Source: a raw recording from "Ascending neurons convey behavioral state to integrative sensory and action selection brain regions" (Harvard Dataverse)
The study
A screen of ascending neurons, which project from the fly's ventral nerve cord to the brain. Axons were imaged by two-photon microscopy in cross-section in the neck connective while tethered adult female Drosophila behaved on a ball, spontaneously or with CO2 puffs. Different lines label different neurons and are not controls of each other.

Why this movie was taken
To show example data for line SS31456, driving OpGCaMP6f (cyan, calcium) and tdTomato (red, activity-independent); whitish means both are bright. Top: side camera, fly facing right, scale unknown. Bottom: simultaneous two-photon image, about 0.24 µm/pixel horizontally, vertical scale unknown. White outlines and magenta numbers (0, 1) are the authors' burned-in axon marks, not fluorescence. 300 frames at 30 frames/s, 0 to 9.97 s; the two-photon image updates only about 4.3 times/s. A CO2 puff comes from a needle in front of the fly at 4.4-4.9 s (±0.2 s). This is a short excerpt of a compressed, shrunk video, picked automatically from the fluorescence traces. Speckle is noise and can hide small changes; black or warped margins are probably padding or motion correction.

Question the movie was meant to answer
Does fluorescence in the marked axons vary with what the fly is doing or with the puff, and if so, when?

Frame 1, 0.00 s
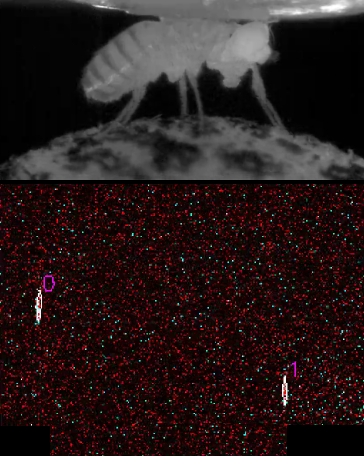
Ascending neurons carry reports from the fly's ventral nerve cord, where leg and body circuits lie, up through the neck connective to the brain. From other work, many such neurons encode self-motion such as walking, resting or grooming, giving the brain context for interpreting sensation and choosing actions. Line SS31456 labels two axons here, cut in cross-section well apart across the connective, probably a left-right pair of one cell type. When such an axon fires, calcium enters through voltage-gated channels and binds OpGCaMP6f, which brightens within tens to hundreds of milliseconds and fades more slowly; tdTomato ignores calcium, so it shows where the axon is and exposes shifts of the tissue. The experiment asks whether either axon's calcium follows spontaneous behaviour or the CO2 puff due at about 4.4 s, which flies can sense and often react to by moving.

At this moment the tethered fly appears to be standing: the visible legs reach the ball in a supporting posture, though one frame cannot exclude a pause between steps. Inside both outlines tdTomato dominates and OpGCaMP6f barely rises above the speckle, so both axons look to be at low calcium, a provisional baseline rather than proof of silence.

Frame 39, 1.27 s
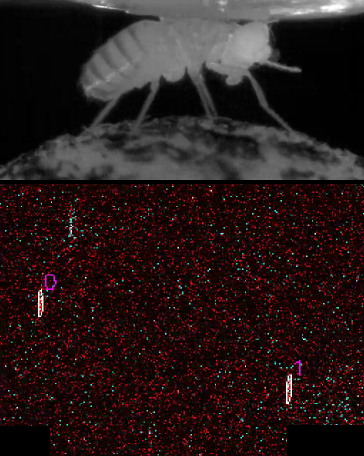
The fly is moving its legs without a visible calcium rise in either marked axon. The ball surface first turned toward the head, most during the first 0.4 s, while the legs changed footing, which suggests a brief bout of backward stepping. The ball then nearly stopped. The opening posture was therefore probably a moment within stepping rather than settled standing. One foreleg was raised forward near 0.43 s, returned to the ball by about 0.83 s and is raised again now, while the other legs mostly support the body. This looks like probing or repositioning by leg motor circuits in the ventral nerve cord, and comes well before the puff.

Within both outlines tdTomato still dominates and OpGCaMP6f stays near the speckle, so these leg movements probably drive the axons little, although weak activity could be hidden. A faint streak outside the outlines contains both signals and changes position abruptly; it may be another process or moving tissue, and its brightness cannot be assigned to either marked axon.

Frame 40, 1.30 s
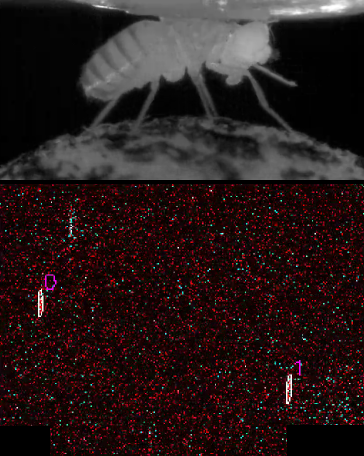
The fly is lowering its raised foreleg while the other visible legs hold their footing and the ball stays almost still. The leg swings down by roughly 15° in one 33 ms step and stays fairly straight, so the movement probably comes mainly from joints near the body, driven by foreleg motor neurons in the front of the ventral nerve cord. Because the leg moves alone and its tip is still clear of the ball, this fits a reach or probe being withdrawn, or the start of foot placement, better than a walking step that pushes the body along. One frame cannot tell these apart.

Neither axon's response to this movement can be read yet: the two-photon image is the same one shown at 1.27 s, so the unchanged OpGCaMP6f is not evidence of silence. Any calcium change tied to the lowering leg could appear only in a later update.

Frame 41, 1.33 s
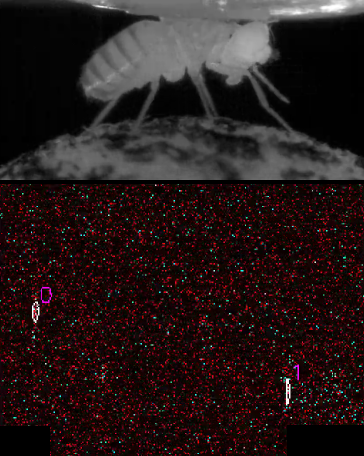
The fly keeps lowering its foreleg. The leg swings down another 20° or so toward the ball, still fairly straight and with its tip clear of the surface, while the other visible legs and the ball hold still. Two successive downward steps at similar speed suggest one continuous, probably motor-driven movement by the foreleg circuit, with the remaining legs supporting the body. Placement on the ball now seems likely, but contact has not happened.

The two-photon image has now refreshed, and neither marked axon shows a clear calcium rise: tdTomato still accounts for most of the sparse signal inside the outlines, with at most isolated OpGCaMP6f specks in axon 0. Axon 0's outline shifts more than axon 1's, so the connective probably deformed, perhaps through body movement, rather than sliding as a block. The unmarked streak has left its former place, more consistent with displacement than with calcium decay, because both its signals vanished together. A delayed or weak response remains possible.

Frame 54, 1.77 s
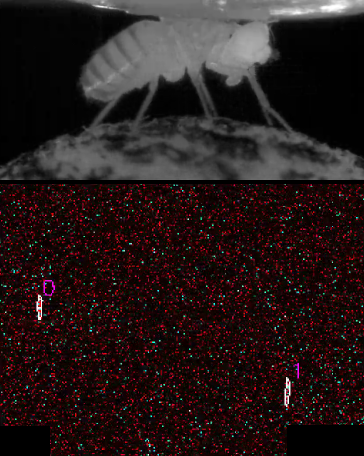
The fly finishes lowering its foreleg and appears to plant it on the ball. The leg descends more slowly than before, passes in line with the other foreleg by about 1.53 s, and by 1.63 s its tip lies near the surface behind that leg's foot, where it stays. The other visible legs keep their footing and the ball barely turns, so this is probably a controlled placement that restores foreleg support, with foreleg motor circuits braking the descent and touch and load sensors in the leg signalling contact. The exact moment of contact is hard to see.

The one new two-photon image shows no clear calcium rise in either axon: tdTomato still dominates within the outlines, with only isolated OpGCaMP6f specks. Single-leg lowering therefore still gives no obvious response, but this image dates from around placement and could miss a delayed one. Axon 0's outline again shifts while axon 1's hardly does, fitting continued uneven deformation of the connective.

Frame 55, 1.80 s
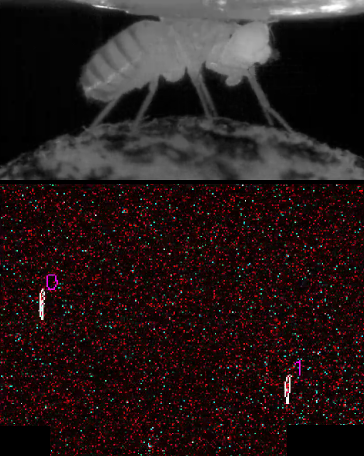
The fly now stands quietly with the newly planted foreleg still down. None of the visible legs changes footing and the ball is still, so leg motor circuits are probably holding posture with steady muscle tone, helped by load feedback from the legs.

The two-photon image has refreshed, giving a look at the axons roughly 0.15 s after the foot appeared to settle. Neither shows a clear calcium rise: tdTomato still makes up most of the signal within both outlines, and the few OpGCaMP6f specks are no denser than the surrounding noise. This makes a strong response to foot placement less likely, since OpGCaMP6f should have begun to brighten by now, but a weak or slower one could still be missed. Axon 0's outline shifts and lengthens while axon 1's moves less. With no matching calcium increase, this probably reflects uneven tissue movement or noisy outlining rather than activity.

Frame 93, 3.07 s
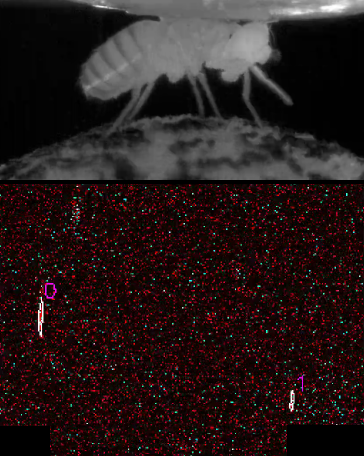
The fly ends its quiet stance by extending its proboscis and then starting to walk, well before the puff. From about 2.44 s the proboscis, until then held slightly out, reaches down beneath the head; it is furthest out near 2.60 s and largely withdrawn by 2.9 s. As it extends, a foreleg is thrust ahead at 2.57 s and the ball rolls briefly toward the abdomen, then back toward the head by about 2.77 s. Only after this rocking does the ball turn steadily toward the abdomen. Leg circuits in the ventral nerve cord have therefore probably passed from postural tone through a few hesitant steps to rhythmic stepping, perhaps on a descending command from the brain. The proboscis has its own motor neurons in the brain, so one state of arousal may have recruited both, but no stimulus for it is visible.

Neither axon shows a clear calcium rise in the images spanning proboscis extension and the first 0.3 s of steady walking: OpGCaMP6f inside both outlines stays sparse and tdTomato still dominates. This argues against a strong, prompt response to either, though a weak or slower one could be hidden. Axon 0's outline is longer and axon 1's shorter, probably tissue movement or noisy outlining. The unmarked streak reappeared during standing as well as now, so its visibility does not report walking.

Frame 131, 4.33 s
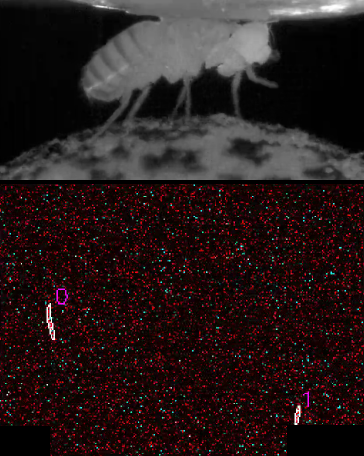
The fly keeps walking, so leg circuits in the ventral nerve cord have probably sustained rhythmic stepping for more than a second, broken by one short pause. The ball nearly stops from about 3.5 to 3.65 s, then turns toward the abdomen again, and all visible legs are repeatedly repositioned. A foreleg reaches almost straight ahead near 3.50 s, as the pause begins, both forelegs are down by 3.70 s, and one is lifted again at 4.13 s and now bent. These high lifts may add forward probing to ordinary swing.

Neither axon shows a clear, sustained calcium rise across several two-photon updates: tdTomato dominates within both outlines. Prolonged walking therefore makes even a slowly building, strong walking response less likely, though a weak one could be hidden. Both outlines now shift, and axon 1's repeatedly reaches the image edge, so tissue movement may cut off some of its signal. The unmarked streak briefly returns at 3.27 and 3.90 s in different places, still not assignable to either axon.

The latest two-photon image was already present at 4.13 s, so it offers a pre-puff reference, not a CO2 response.

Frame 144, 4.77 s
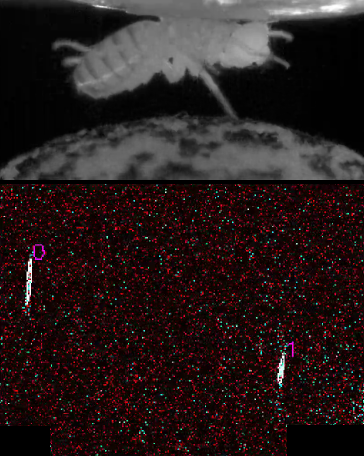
The fly breaks off walking and reacts violently around the expected puff time. It is still on its feet at 4.44 s, but one frame later, at 4.47 s, both forelegs are thrown forward and both hindlegs back beside the abdomen, leaving a middle leg as a prop until 4.57 s. At 4.60 s no leg touches the ball. A middle leg reaches it at 4.67 s and a hindleg at 4.70 s, all contact is lost again at 4.74 s, and a middle leg now props the body. This is probably a startle or escape-like struggle driven by rapid leg motor commands, perhaps triggered by CO2 or air flow.

Both axons now probably show their first calcium rise. In the image shown from 4.37 s axon 0 is still mainly tdTomato-positive and axon 1 at most slightly raised. By 4.60 s both contain bright OpGCaMP6f alongside tdTomato, and OpGCaMP6f extends beyond both outlines without a matching gain in tdTomato there. Both axons shift, so movement into focus may contribute, but it should have affected both markers. Puff sensation and vigorous movement coincide too closely to separate. A movement signal is plausible: in another line, moonwalker ascending neurons became active when flies extended all six legs against the ball (PMC6197219). Ordinary walking gave no such rise here.

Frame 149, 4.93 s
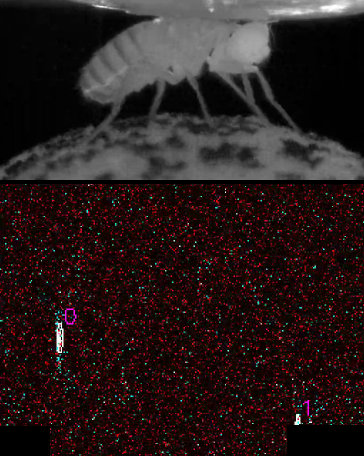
The fly ends its struggle and regains a supported posture within about 0.1 s. At 4.77 s a single middle leg props it; by 4.80 s the hindlegs have swung down from beside the abdomen and a second middle leg is down, then one foreleg lands by 4.83 s and the other by 4.87 s. Motor circuits across the ventral nerve cord have probably switched from violent extension to coordinated support, helped by leg touch and load sensors. The ball then turns modestly toward the abdomen while some legs reposition, which may be the first forward step. Recovery falls near the nominal puff end, so it cannot be tied to the CO2 stopping.

Axon 0 probably remains calcium-elevated: in the image first shown at 4.83 s, OpGCaMP6f accompanies tdTomato and spreads above and below the outline. That image largely reflects the struggle or landing, so it says little about activity after recovery. Axon 1 is still bright, but tissue movement has carried it to the image edge, so its calcium level cannot be judged reliably.

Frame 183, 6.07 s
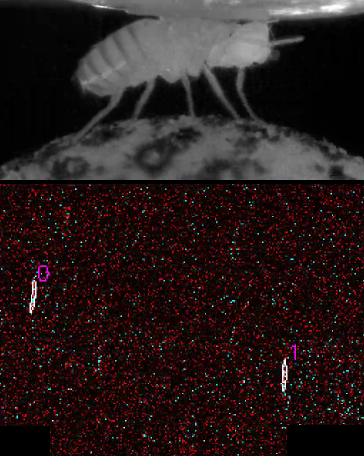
The fly resumes forward walking after a brief recovery stance. The ball is almost still from about 5.0 to 5.31 s, when a hindleg is held back beside the abdomen and a foreleg is lifted. The modest ball movement near 4.93 s was therefore more likely a postural adjustment than the start of sustained walking. Stepping then begins in a burst: the ball spins fast toward the abdomen from about 5.34 to 5.57 s, nearly stops until about 5.77 s, and turns again at a gentler pace, so leg circuits have probably returned to rhythmic stepping. One foreleg now reaches ahead at head height, as in the high lifts before the puff.

Calcium in the axons is probably falling, sooner in axon 0. In the image shown from 5.07 s, while the fly stands, axon 1 is still clearly OpGCaMP6f-bright and axon 0 only partly so. By 5.31 s axon 0 looks mainly tdTomato-positive again, while axon 1 keeps OpGCaMP6f in and around its outline; by 5.54 to 5.77 s it too is near its earlier range, although scattered nearby signal obscures weak changes. The fast walking burst brings no new rise, which favours a response to the puff or struggle over one to walking. Clearance of calcium and OpGCaMP6f unbinding could explain the decline, but continued tissue shifts may contribute.

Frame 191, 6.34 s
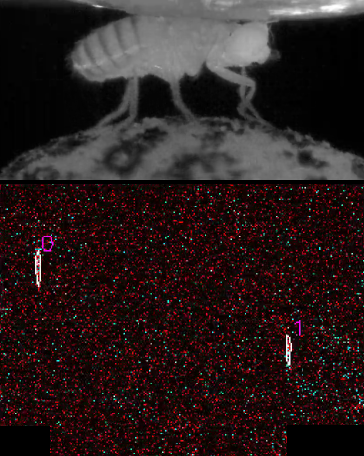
The fly briefly interrupts forward walking and gathers its legs beneath the body. The ball turns toward the abdomen until about 6.17 s, rolls back toward the head for roughly 0.1 s, and is turning toward the abdomen again by about 6.3 s. The raised foreleg lands by 6.10 s; a foreleg is extended again at 6.17 s, perhaps the other one, and comes down by 6.24 s. Both hindlegs are brought forward, the abdomen rises, and the forelegs end bent with their feet close together. Leg circuits have probably inserted a short postural adjustment into walking, with the rollback coming from braking, repositioned feet or a small backward push. The foreleg posture could precede grooming, but no rubbing is visible.

Neither axon shows a clear new calcium rise in the single two-photon update, first shown at 6.24 s: tdTomato dominates within both outlines, and the OpGCaMP6f specks scattered beside axon 1 cannot be assigned to it. Both axons shift together by similar amounts, so the connective probably moved largely as a block with the posture change. That image covers the start of the interruption, so a delayed response to it remains possible.

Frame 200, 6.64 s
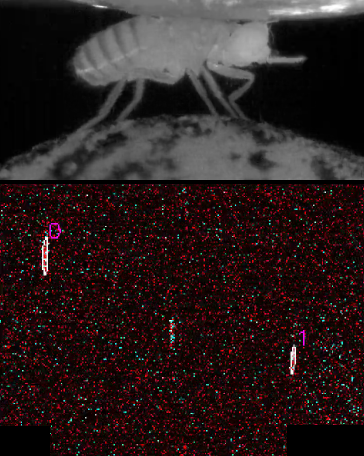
The fly walks forward in fits and starts after gathering its legs. The ball keeps turning toward the abdomen until about 6.44 s, nearly stops, and then only creeps until about 6.60 s. The hindlegs extend backward, then separate as one shifts forward, and by 6.60 s both middle legs are angled forward. One foreleg then extends straight ahead within about 33 ms, repeating the earlier high lifts, while the other stays bent beneath the head. The gathered posture was therefore probably a short interruption in stepping rather than preparation for grooming. Leg circuits are returning to alternating support and swing, perhaps with added probing.

Neither axon shows a clear calcium rise in the one new two-photon image, first shown at 6.47 s: tdTomato dominates within both outlines. This image gives little support for a strong delayed response to the interruption, but it predates the latest foreleg extension. The axons shift in opposite vertical directions, so the connective probably deformed this time. The unmarked streak, containing both signals, reappears between them, which fits tissue moving into view better than selective calcium activation.

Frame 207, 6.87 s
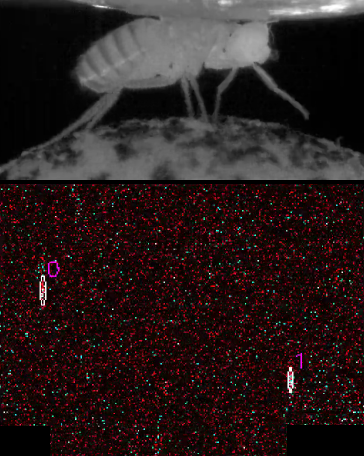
The fly keeps walking forward, and its forelegs now show a quick step rhythm. The foreleg that was extended at head height comes straight down and reaches the ball by about 6.74 s. A foreleg, perhaps the other one, extends ahead again by 6.84 s and is already swinging down now. Meanwhile the ball keeps turning toward the abdomen, the middle-leg feet are carried back with it, and the hindlegs end stretched behind. Reaches about 0.2 s apart, each followed by a rapid descent, make these high lifts more likely exaggerated swing phases than the separate probing I suggested earlier. Foreleg circuits are probably alternating fast swing with load-bearing stance.

Neither axon shows a clear calcium rise in the one new two-photon image, first shown at 6.70 s. A few OpGCaMP6f specks lie in axon 1 and just above axon 0, too sparse to separate from noise. Because this image predates the latest reach, it cannot test it. Both axons shift the same way but unequally, and the unmarked streak vanishes, again fitting tissue movement.

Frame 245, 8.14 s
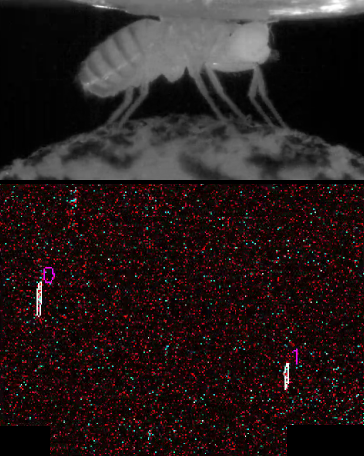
The fly ends its walking bout and settles into a standing posture, but only after switching direction several times. From about 7.0 to 7.2 s the ball rolls toward the head, then it turns toward the abdomen until about 7.44 s, and rolls toward the head again until about 7.64 s. Each reversal covers about as much ball surface as the opening backward bout. Stepping continues meanwhile, with one foreleg folded beneath the head at 7.30 s, so these are probably short backward steps or active braking rather than passive rebound. After that the middle legs and hindlegs largely hold their footholds, the forelegs adjust only slightly, and the ball creeps toward the abdomen. Leg circuits have probably replaced rhythmic swing with steady, load-supported tone.

Neither axon shows a clear calcium rise across several two-photon updates spanning walking, reversals, stopping and roughly 0.4 s of stance. tdTomato still dominates within both outlines, and the few OpGCaMP6f specks in axon 0 now are not separable from noise. A strong response to stopping or stepping backward therefore becomes less likely. Axon 0 shortens sharply in the image shown from 6.94 s, then recovers, fitting connective movement during stepping. The OpGCaMP6f-rich streak far from the outlines at 7.50 s and now belongs to neither marked axon.

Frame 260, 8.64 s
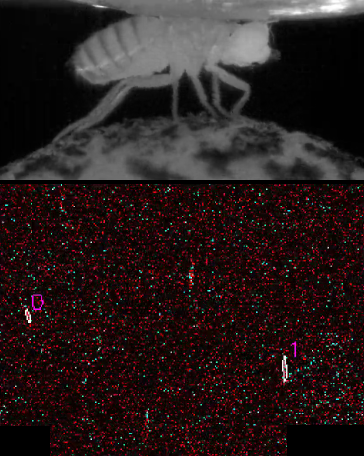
The fly breaks its stance after roughly 0.7 s and walks forward again without any new puff. It holds its footholds until 8.40 s, but by 8.47 s one middle leg has left its foothold, a foreleg is thrust ahead and the ball is turning toward the abdomen. The lifted middle leg lands further forward by 8.54 s while the other is carried back in stance. By 8.64 s the raised foreleg has come down, and the hindlegs stretch back as the abdomen rises. Leg circuits have therefore probably gone from steady tone to coordinated stepping within a fraction of a second, again with an exaggerated foreleg swing.

Neither axon shows a clear calcium rise in two new images, one from around the end of stance and one spanning walking onset. Axon 0's outline, however, has shifted and shrunk sharply while axon 1's moves little, so a weak response there would be hard to read. The unmarked streak returns between them, again fitting uneven tissue movement as stepping starts.

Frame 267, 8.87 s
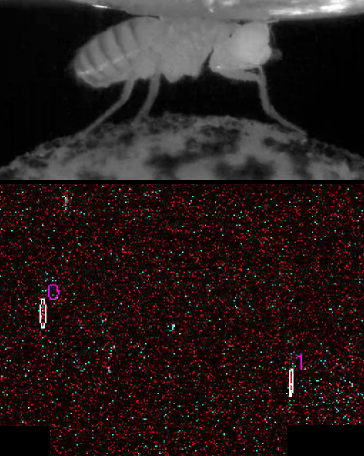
The fly briefly interrupts its new walking bout, then drives forward again with an unusually long foreleg reach. The ball rolls toward the head from about 8.64 to 8.71 s; the hindlegs still trail behind at 8.67 s and are drawn in under the abdomen by 8.70 s. This resembles the earlier rollbacks, probably braking or a small backward push. By 8.74 s one foreleg is thrust out ahead and the ball has begun to turn toward the abdomen again. The other foreleg then straightens and lands far ahead by 8.80 s, while the raised one is held at head height. The raised leg drops beside it by 8.84 s, and the ball turns quickly toward the abdomen. With both forefeet planted ahead together, leg circuits probably depart briefly from strict left-right alternation. The middle legs are now hard to see.

Neither axon shows a clear calcium rise in the one new two-photon image, shown by 8.80 s, which again argues against a strong walking-onset response. Axon 0's outline regains its length, tdTomato still dominates both outlines, and the central unmarked streak vanishes, fitting tissue movement.

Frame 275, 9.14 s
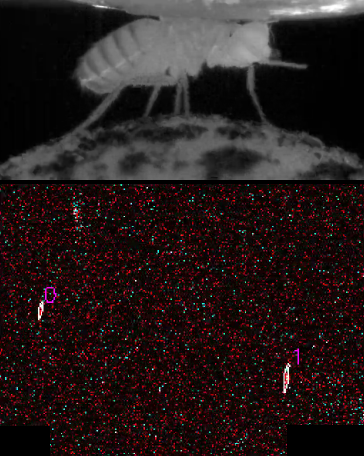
The fly now walks forward steadily, without another rollback, so its leg circuits have probably returned to alternating support and swing after the long double-foreleg reach. By 8.90 s one middle leg has swung forward to the ball. A foreleg is thrust out at head height at 8.94 s, another reach follows lower at 9.00 s, and head-height reaches come again at 9.07 s and now, with a foreleg planted between. Reaches about 0.07 s apart, while a foreleg bears weight, would fit left and right forelegs alternating, each stepping about every 0.13 s; at this camera rate, however, some steps may be missed. The ball turns toward the abdomen throughout, so the planted legs are producing propulsion.

Neither axon shows a clear calcium rise in the one new two-photon image, first shown at 9.04 s: tdTomato still dominates within both outlines. Axon 0's outline shortens and tilts much more than axon 1's, again fitting uneven tissue movement and leaving a weak response there hard to read. The unmarked streak near the edge brightens in both signals as it shifts, which favours movement into focus over selective calcium activation.

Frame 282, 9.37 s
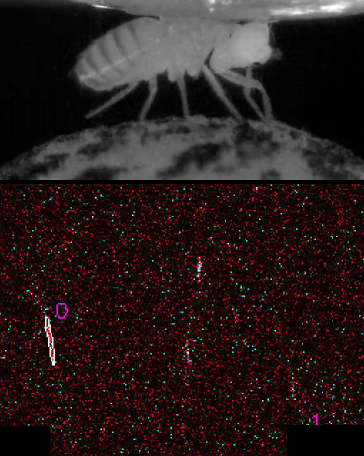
The fly keeps walking forward as its forelegs trade swing and stance, then its drive fails. The reaching foreleg drops to the ball by about 9.20 s and bears weight. A foreleg is raised above head height at 9.24 s, about 0.1 s after the last reach, and is down by 9.27 s, when the other is folded backward; by 9.30 s a foreleg, probably the folded one, is thrust ahead, and it is down by now. Such short intervals again favour exaggerated, probably alternating swings. The ball turns quickly toward the abdomen until about 9.33 s, then nearly stops, when both forefeet are down and a hindleg has lifted clear. Leg circuits may be braking or just passing between steps.

Axon 0 shows no clear calcium rise in the one new two-photon image, shown by 9.27 s: tdTomato dominates the outline, with a few OpGCaMP6f specks above it. Its outline lengthens sharply while axon 1's disappears at the image edge, so axon 1's calcium cannot be judged. Two unmarked streaks now appear between them, fitting strong, uneven connective movement.

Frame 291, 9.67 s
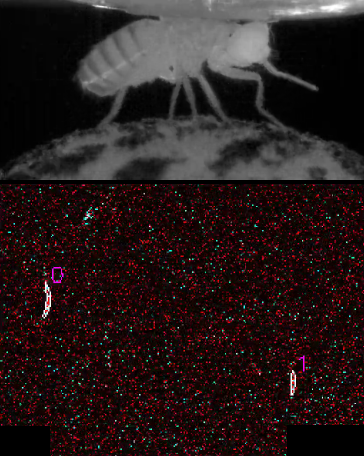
The fly brakes, nearly stalling the ball from about 9.34 to 9.54 s, and then steps backward: the ball rolls toward the head, quickly by 9.61 s, and is still doing so at 9.67 s. The slowing at 9.37 s was therefore the end of the forward bout rather than a passage between steps. The lifted hindleg swings forward and lands beside its partner by 9.47 s. A foreleg extends ahead by then and rises above head level by 9.51 s; both forelegs appear stretched forward at 9.57 s, one is down by 9.60 s, and one is raised above the head again at 9.64 s. The early lift, with the ball almost still, looks more like probing than propulsive swing, while the later ones accompany the reversal. Hindlegs and middle legs change footing as the ball reverses, so leg circuits have probably switched to backward stepping, as at the start, rather than letting the ball rebound passively.

Neither axon shows a clear calcium rise in the one new two-photon image, shown by 9.54 s. Axon 1 is back in view and mainly tdTomato-positive, so its disappearance probably reflected tissue movement. Axon 0 shortens and curves. The OpGCaMP6f-rich streak now near the edge lies outside both outlines. This image predates the backward stepping.

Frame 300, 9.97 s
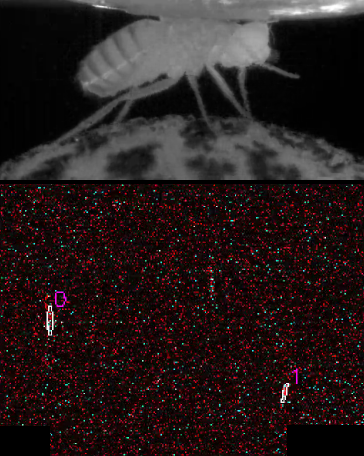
The fly steps backward until about 9.78 s, then turns back to forward walking, which it is still doing at the end. The ball rolls toward the head, slowing, until about 9.78 s, reverses, and turns toward the abdomen from then on. Over the whole reversal, from about 9.54 s, it rolled back about twice as far as in the opening bout, which makes a passive rebound unlikely. A foreleg is extended at 9.77 s, raised above the head at 9.87 s and extended again now, with landings between. A hindleg is stretched far back by 9.94 s. Leg circuits probably keep cycling swing and stance in both directions, mixing high reaches with propulsion.

Neither axon shows a clear calcium rise in the two new images, shown by 9.74 s, late in the backward bout, and now. tdTomato dominates both outlines, and the few OpGCaMP6f specks in axon 0 resemble noise. Diffuse OpGCaMP6f beside axon 1 thins, and the unmarked streaks change place, fitting tissue movement.

Over the whole excerpt, the only convincing rise accompanied the puff and struggle. Repeated forward walking, backward stepping and stopping gave no comparable signal, so these axons probably report the puff or an intense reaction, but one trial with tissue movement cannot separate those causes or exclude weak walking signals.

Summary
Ascending neurons carry signals from the ventral nerve cord, where leg circuits lie, through the neck connective to the brain. In the two marked SS31456 axons, probably a left-right pair, firing should admit calcium and brighten OpGCaMP6f, while tdTomato tracks axon position.

The fly first stepped briefly backward, probed with a foreleg, planted it by about 1.63 s and stood quietly until about 2.5 s. It extended its proboscis, rocked, and walked steadily forward from about 2.8 s, and both axons stayed near baseline. Around the expected puff, at 4.47 s, it threw its forelegs forward and hindlegs back, and at 4.60 s no leg touched the ball. OpGCaMP6f then probably rose in both axons. Footing returned by 4.87 s and fast walking began at about 5.34 s, while calcium probably fell: axon 0 looked low by 5.31 s, axon 1 by 5.54 to 5.77 s. Later walking, a stop near 7.64 s, a restart near 8.44 s and backward stepping from 9.54 to 9.78 s brought no comparable rise.

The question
Partly. Fluorescence probably rose in both axons once, between the images first shown at about 4.37 and 4.60 s. It remained raised in axon 0 in the image shown at 4.83 s and in axon 1 at 5.07 and 5.31 s, after the fly had regained its footing, and was back near its earlier range in both by about 5.8 s. Standing (1.80 s), proboscis extension (2.50 to 2.74 s), forward walking (2.97, 4.13, 6.47, 8.80 and 9.97 s) and backward stepping (9.74 s) showed no clear rise, so a strong walking response is unlikely, though weak ones could hide in the noise. The rise may report CO2, airflow or violent movement: one puff coincided with the struggle, and the slow two-photon updates cannot order them. Axons also shifted strongly, so movement into focus may contribute, although tdTomato beyond the outlines did not brighten with OpGCaMP6f.

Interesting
1. The fly lost ball contact during the struggle as axon calcium probably rose. These axons might report lost leg load or extreme leg extension rather than the puff itself. This is speculative, but moonwalker ascending neurons, a different type, were active when flies extended all six legs against the ball (PMC6197219). Removing the ball without a puff, and puffing air or CO2 onto flies with immobilised legs, would separate these causes, ideally with a tdTomato-normalised signal.

2. The walking fly repeatedly thrust a foreleg to head height, about 0.2 s apart at 6.64 to 6.84 s and only about 0.07 to 0.1 s apart at 8.94 to 9.30 s, probably with left and right alternating. Foreleg circuits may mix swing with searching, or the tether height may exaggerate swing. I am confident of the reaches, not their purpose. Faster three-dimensional leg tracking at different ball heights would test this.

3. The ball rolled toward the head near 6.17 to 6.27, 7.0 to 7.2, 7.44 to 7.64, 8.64 to 8.71 and 9.54 to 9.78 s, interrupting or ending forward walking. The last roll was about twice the opening backward bout. I am confident of the reversals; the longer ones are probably backward stepping, and the short ones may be braking. Ball-rotation sensors with leg tracking or motor-neuron recordings could distinguish these from passive rebound.

